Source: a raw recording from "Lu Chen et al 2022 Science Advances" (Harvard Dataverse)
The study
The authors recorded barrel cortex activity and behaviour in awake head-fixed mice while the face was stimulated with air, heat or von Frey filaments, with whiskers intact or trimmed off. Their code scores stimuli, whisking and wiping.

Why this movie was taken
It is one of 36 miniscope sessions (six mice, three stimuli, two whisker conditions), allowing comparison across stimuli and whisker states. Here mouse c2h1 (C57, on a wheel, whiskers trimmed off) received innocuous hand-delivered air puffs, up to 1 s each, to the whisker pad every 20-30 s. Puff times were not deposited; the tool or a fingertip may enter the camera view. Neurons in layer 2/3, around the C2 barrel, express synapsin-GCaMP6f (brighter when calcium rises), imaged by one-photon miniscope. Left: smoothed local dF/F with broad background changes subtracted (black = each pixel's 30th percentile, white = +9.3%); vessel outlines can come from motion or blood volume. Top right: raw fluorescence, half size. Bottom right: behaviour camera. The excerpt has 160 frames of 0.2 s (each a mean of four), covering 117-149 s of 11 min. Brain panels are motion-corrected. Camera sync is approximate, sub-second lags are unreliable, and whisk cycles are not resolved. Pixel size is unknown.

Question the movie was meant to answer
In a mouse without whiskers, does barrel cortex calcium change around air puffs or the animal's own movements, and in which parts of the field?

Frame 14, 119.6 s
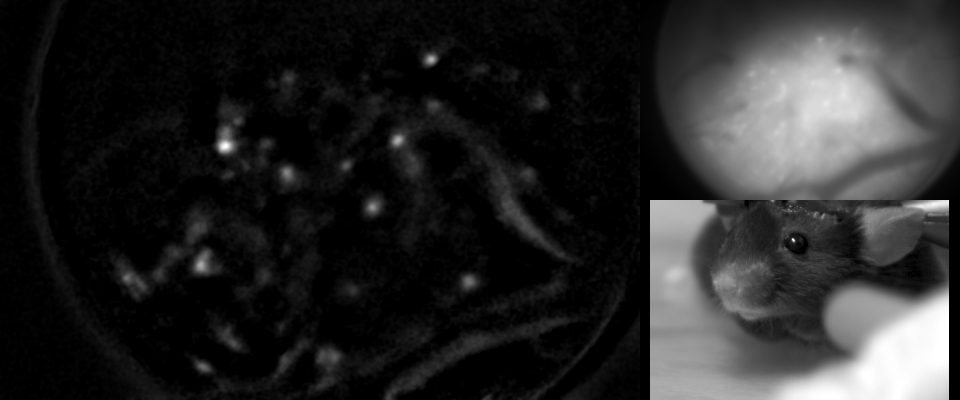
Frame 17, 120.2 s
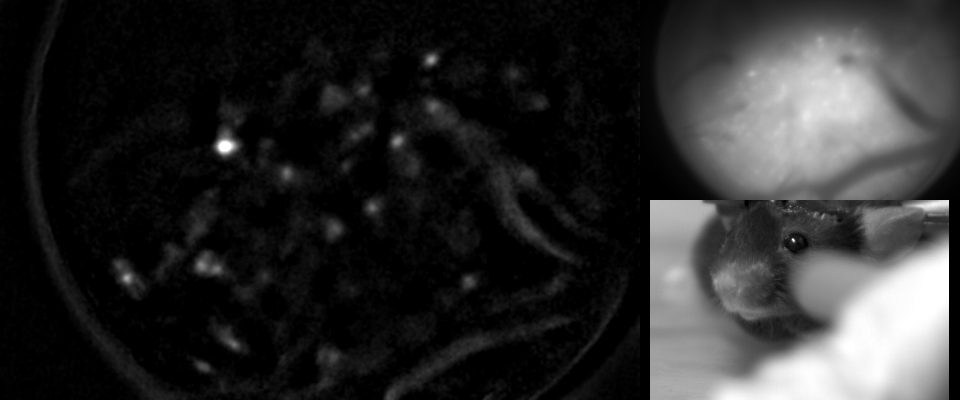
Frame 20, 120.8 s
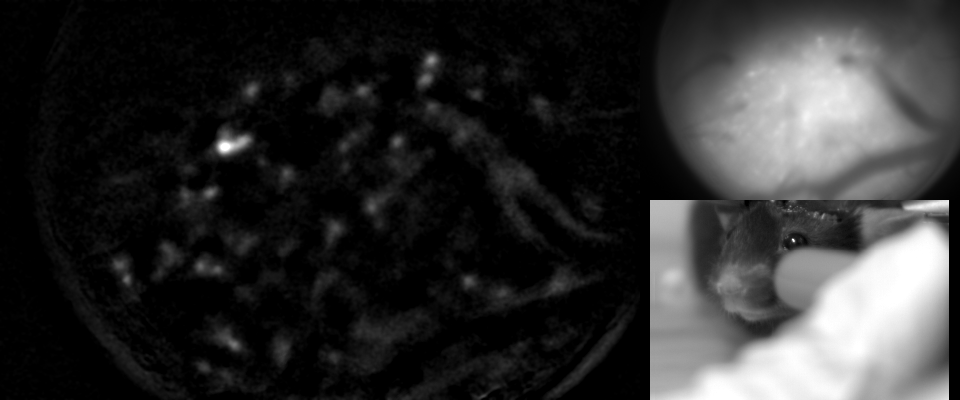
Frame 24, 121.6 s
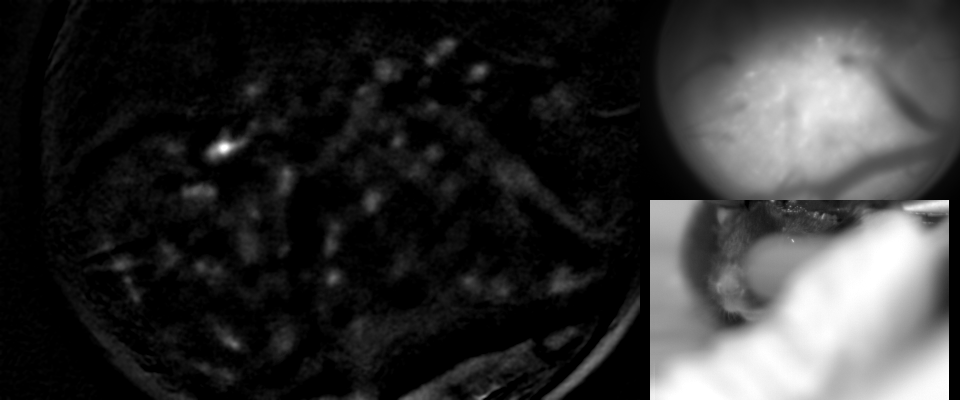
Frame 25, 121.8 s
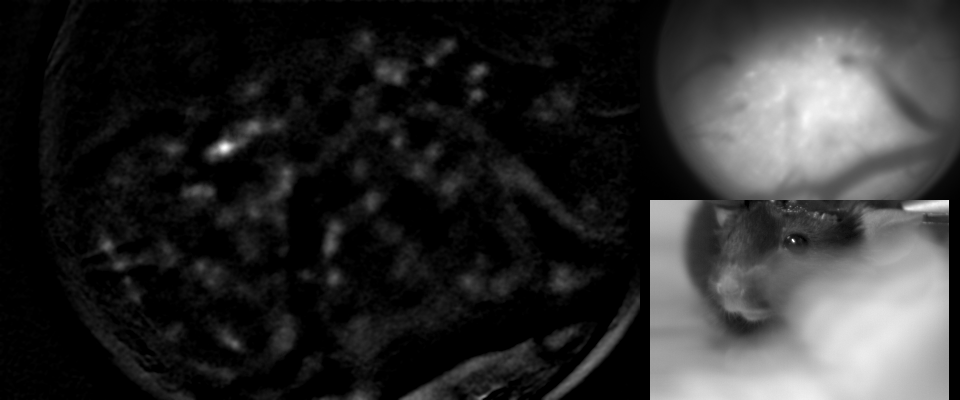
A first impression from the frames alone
Persistent strong activity passes along a local group for more than ten seconds. One left-side site is bright from about 119.6 s and surges again after the run. Dominance passes to its adjacent partner by 129.5 s, while a cell just below surges from about 129 s and holds until about 132.1 s. GCaMP6f decays within about a second, so repeated or continued spiking is needed. Such prolonged output from layer 2/3 is unusual beside generally sparse firing. The staggered order resembles a local relay, through recurrent excitation with competition (inference). Cross-talk between overlapping cells, or chance among many active cells, remains possible.

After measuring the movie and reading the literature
Neighbouring cells glow long, without repeatable order
In one 32-second clip from one mouse, three neighbouring spots in touch cortex stayed bright for seconds, each brightening several times, but they did so in no repeatable order, so the clip does not show activity being handed from cell to cell.

The tests that would decide this could not be run: order across the whole 11 min, demixing of original data, spikes and cell type. Within the 32 s clip, the finding splits into a real observation and an unsupported mechanism.

Three fixed bright sites exist. Peaks jump between two positions 13 pixels apart while residual shift is at most 0.3 pixel, so one cell sliding is excluded. Unclipped fluorescence rises 21-31%. The first site is the only one of 147 above 5% for at least 10 s (13.5 s in total).

The sequence as described is wrong. Onsets run up 118.2, low 119.4, below 122.2, low 123.4, up 125.1, below 128.7, low 128.9, below 129.9 s. At 129.5 s the original site is dominant again. Low led up in 1 of 3 onsets, and up led low in 2 of 3. In the second run only up fires.

Whether firing was persistent cannot be settled. If calcium signal decays over 2-3 s, as transients across this field and five other movies do (medians 2.0-2.9 s), drive epochs last about 1-3.4 s. If it decays over 0.7-1 s, the same traces require 8.7-14.5 s of nearly continuous drive at low. On that assumption long drive is common in the field (median 12.3 s in total over 60 active ROIs), so the group would not be different in kind. Indicator decay was not calibrated here.

The relay has little support. Three-cell chains are at chance (53 vs 52.1, p=0.42), and lagged neighbour correlations are about zero. One switch at 125.1 s looks like competition, but neighbours' onsets do not steepen decline at 9-16 pixels (7 and 8 cases in two movies). A slight effect at 16-32 pixels coincides with my subtraction ring.

Against my reading, neighbours succeed each other more than shuffles predict in this movie (p=0.005), even beyond 18 pixels (p=0.003). It is seen in 1 of 6 movies, falls to p=0.25 without this group, and is above the null in all six lag bins from 0.6 to 20 s, so it suggests shared local excitability (inference). Synchronous neighbour onsets exceed chance in two other movies. Quiet-period onsets also lock weakly to face movements (p=0.026, post hoc).

The record makes no such claim; the paper was not found. Sustained L2/3 activity around running is known (PMC6565743). I rate the relay at about 4%.

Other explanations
1. Local relay with competition, about 0.04. For: low's plateau (apparent tau 12 s) turns to decline (2.8 s) as up rises at 125.1-125.4 s. Against: one instance. Over 7 neighbour onsets in this movie and 8 in c2h1_full (9-16 px), decline does not steepen more than in cells over 100 px away (-0.06 vs -0.11; 0.00 vs -0.02). At 16-32 px it steepens slightly more here (-0.176, 21 cases), but that is the distance of my subtraction ring; zero-lag correlation is also negative there (-0.14).

2. Small movements time the bursts, about 0.3, compatible with the main explanation. For: face peaks at 124.9 and 128.3 s precede up (125.1) and low/below (128.7-128.9). Quiet-period onsets are locked to 11 face peaks (1.74 vs 1.36 per frame, circular-shift p=0.026). Against: post hoc, one clip, different cells each time, approximate camera sync.

3. Truly continuous firing, about 0.3: not excluded.

4. One source shifted by registration, under 0.02: a check.

5. Cross-talk between low and up as full cause, about 0.1. For: zero-lag correlation 0.24 at 9-18 px (16 pairs). Against: two distinct peaks with different onsets.

6. Interneurons or overfilled cells as contributor, about 0.3: untested.

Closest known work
Nearest: PMC6565743 (opened at passages). Same: awake mouse L2/3 barrel cortex, sustained activity with running, large transients read as bursts. Differs: two-photon R-CaMP1.07, texture touch, no neighbour relay. Left as new: only this unordered cluster in one clip.

PMC9485231 (passages): touch response concentrated in about 1% of superficial neurons, in ensembles; GCaMP6s, task, no slow hand-over.
PMC8285106 (passages): long indicator decay carries signal forward, bursts are over-represented; visual cortex.
PMC8060029 (passages): spike-to-fluorescence calibration in V1 L2/3, neuron-to-neuron differences; I did not obtain a decay value for this preparation.
PMC8489558 (passages): nearby wS1 neurons functionally connected; electrodes, anaesthetised rats.
PMC8376248 (passages): L2/3 ensembles and sequences stable across days; visual cortex.
PMC8632658 (passages): calcium signals slow, up to seconds; barrel cortex.

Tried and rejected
Rejected: registration shift; clipping as sole cause; ordered chains, p=0.42; repeated one-way pairs, 21 vs null 18.6, 97.5th percentile 26.5; lagged correlation, about 0 (the same measure detects 0.24 zero-lag overlap); steeper decline at neighbour onset at 9-16 px.

My first claim of short bursts was weakened: the a check fit (R2 0.977-0.981, tau 3.1-3.7 s) capped each burst at about 1.6 s, and up's 125.1 s and below's 128.7 s events still had weight at the cap. Free deconvolution shows the result depends on decay.

Against my reading, kept: succession excess in this movie and synchronous-neighbour excess in two others.

Could not run: the 11 min order test, two-photon imaging, cell-type labels and constrained factorisation on original data. Same-mouse matching gave offset +22,-2 px, NCC 0.93; low-like events at 117.6 and 138.7, up-like at 127.9 and 129.3 s.

Processing: 0.2 s averaging (mean of four) hides sub-0.2 s order and smooths onsets but cannot make seconds-long decay; one-photon blur and background subtraction can mix neighbours and create negative surrounds; the 32 s excerpt limits each cell to 3-4 onsets, so an apparent order can easily arise by chance.

